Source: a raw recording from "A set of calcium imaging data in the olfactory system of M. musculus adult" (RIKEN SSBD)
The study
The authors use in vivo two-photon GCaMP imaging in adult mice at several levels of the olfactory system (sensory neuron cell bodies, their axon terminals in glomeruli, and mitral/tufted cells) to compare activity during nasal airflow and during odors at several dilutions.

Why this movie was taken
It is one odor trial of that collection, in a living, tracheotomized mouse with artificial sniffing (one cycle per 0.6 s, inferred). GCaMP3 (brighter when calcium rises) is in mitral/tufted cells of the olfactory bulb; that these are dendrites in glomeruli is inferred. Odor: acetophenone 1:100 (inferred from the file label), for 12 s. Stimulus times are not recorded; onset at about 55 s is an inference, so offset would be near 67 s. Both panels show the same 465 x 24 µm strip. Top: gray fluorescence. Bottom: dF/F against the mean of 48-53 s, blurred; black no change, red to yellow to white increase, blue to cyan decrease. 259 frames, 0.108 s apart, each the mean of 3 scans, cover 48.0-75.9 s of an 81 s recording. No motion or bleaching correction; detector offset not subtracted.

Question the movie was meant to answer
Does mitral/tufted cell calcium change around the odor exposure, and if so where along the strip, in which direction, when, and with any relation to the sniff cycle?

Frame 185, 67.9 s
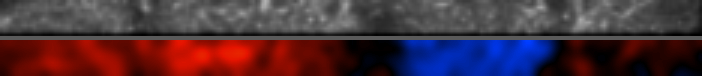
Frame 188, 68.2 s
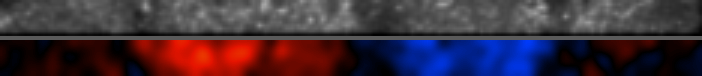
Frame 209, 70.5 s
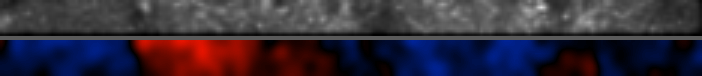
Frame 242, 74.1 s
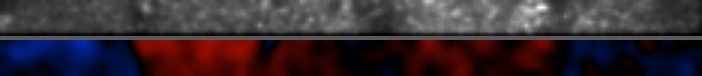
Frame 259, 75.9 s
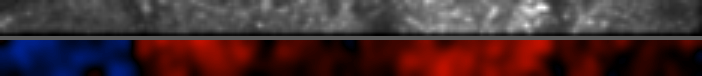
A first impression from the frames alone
Calcium stays raised for more than 8 s after the odor volleys stop. Seen: the nearer half remains about 9-22% above reference from 68.2 to 75.9 s, while the first end glomerulus is below reference and silent, so light scattered from that glomerulus cannot supply the signal. The rise is largely tonic, with only a weak rhythm. Inference: persistent depolarization or firing, slow sensory input from retained odor, or loss of tonic inhibition. It outlasts GCaMP3 decay, because the end glomerulus returned to reference within about 0.8 s of its last plateau.

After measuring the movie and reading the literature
One smell-input patch stays bright after odor ends
In one field of one mouse's olfactory bulb, a patch of presumed output-neuron branches stayed about 18 to 39 percent brighter than before the odor for more than 8 seconds after its strongly driven neighbour gave its last pulse, in all 4 of 4 trials; why is not known.

The tests that would decide the cause could not be run: no blank trial, no sensory-terminal imaging and no trial with airflow stopped were available, and the record ends at 75.9 s. What follows is one field in one animal, four trials.

After the odor, most of the strip behaves as expected. The strongly driven first glomerulus gives its last volley near 67 s, is below +5% about a second later, and then sits some 6-13% under its pre-odor level. The neighbouring patch stays up in 4 of 4 trials: 25-39% above reference just after offset and 18-25% at the end. The farther half does the same more weakly, 15-22% falling to 8-12%.

Display choices cannot make this. Averaging three scans and smoothing over 4 µm blur less than a second and a few microns, whereas the tail lasts over 8 s across a broad patch; gray and dF/F panels agree approximately. The pre-odor reference is flat and the patch resets between trials. The excerpt does hide when the signal returns to baseline, so the fitted 9-17 s decay is an extrapolation. Lateral shift is zero in the patch; axial shift was not measured, and fine structure does change somewhat after odor (0.94 against 0.98-0.99), which selective activation or slight defocus could both give.

Several measurements go against a neat story. The patch's mean rises 4-10 points when the volleys stop, which looks like release from inhibition, but it was already climbing before offset, and the later level only reaches the top of its earlier sniff swings. The farther half is also antiphase to the first glomerulus yet shows no step. The weak sniff rhythm after odor exceeds chance in 4 of 4 trials, but in one it is hardly larger than before the odor, and another region carries a resting airflow rhythm.

So the tail is seen; its cause is not. Lasting input to an odor-sensitive glomerulus fits the large onset, adaptation and slow decay, and persistent firing within the bulb fits nearly as well. Slow indicator decay does not, because the neighbour falls with a time constant near 0.45 s.

The nearest paper opened, PMC8059884, describes glutamate increases on mitral/tufted dendrites that return slowly after odorant offset. Earlier work titled 'odor afterimage' and 'odor-induced persistent discharge' could not be read. The source article was not accessible. What remains new is a well-repeated single example of a known phenomenon.

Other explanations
1. Bulb-intrinsic persistent firing or depolarization, about 33%. For: mostly tonic tail, precedent in mitral cells. Against: nothing here separates it from lasting input.
2. Release of inhibition or rebound as the main cause, about 4%. For: A's mean rises at offset and is antiphase to G1 in 4 of 4. Against: A stays above its own pre-odor level, it was ramping before offset, and B lacks the step.
3. Indicator kinetics, <2%: G1 falls with tau 0.42-0.46 s in the same strip.
4. Focus shift, motion, bleaching, scatter, about 5%. Against: zero lateral shift in A and B, sharp borders, neighbours at or below reference, repeatable maps. For: structure correlation drops and axial movement was not measured.
5. Slow unrelated baseline ramp, about 1%: flat at 53-55 s and reset between trials.

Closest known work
Nearest opened: PMC8059884, glutamate imaging on mitral/tufted dendrites; reports 'prolonged increases that returned slowly to baseline after odorant offset' in some glomerulus-odor pairs. Same compartment and kind of time course; differs in reporter and shorter odor. What is left as new: only a further instance, in calcium, after 12 s of acetophenone with artificial sniffing, beside a glomerulus that shuts off quickly.

PMC4219419 (opened): 15 s odors; mitral cells with slow rise and decay and occasional off-responses, tufted cells adapt. Differs: cell bodies.

PMC3578271 (opened): OFF responses in 3% of responding juxtaglomerular cells and 2% of glomerular regions. Differs: a response to offset, not a tail after an ON response.

PMC6597857 (opened): mitral excitation to artificial inhalation outlasting sensory input, on a shorter scale; authors think disinhibition unlikely.

PMC8578712 (opened): cites Matsumoto 2009 for metabotropic receptors in prolonged odor-evoked mitral/tufted responses.

PMC3761593 (Patterson 2013, 'persist as an odor afterimage'): tried, not available. Matsumoto 2009 ('Odor-induced persistent discharge of mitral cells'): not found. Both seen by title in reference lists; likely the closest, details unread.

PMC4585128 (opened): habituation after odor, a different effect.

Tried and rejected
Rejected: slow indicator decay, lateral motion, bleaching or unrelated ramp, scatter from G1, saturation and duplicate frames. Withdrawn after a check: the offset step as clean evidence of release from inhibition. Corrected: A-to-G1 phase is 191-200 degrees. A check failed on a library argument and was redone as a check. Not testable: blank trial, terminals, other odors, odor duration, airflow stop, axial focus, time after 75.9 s.

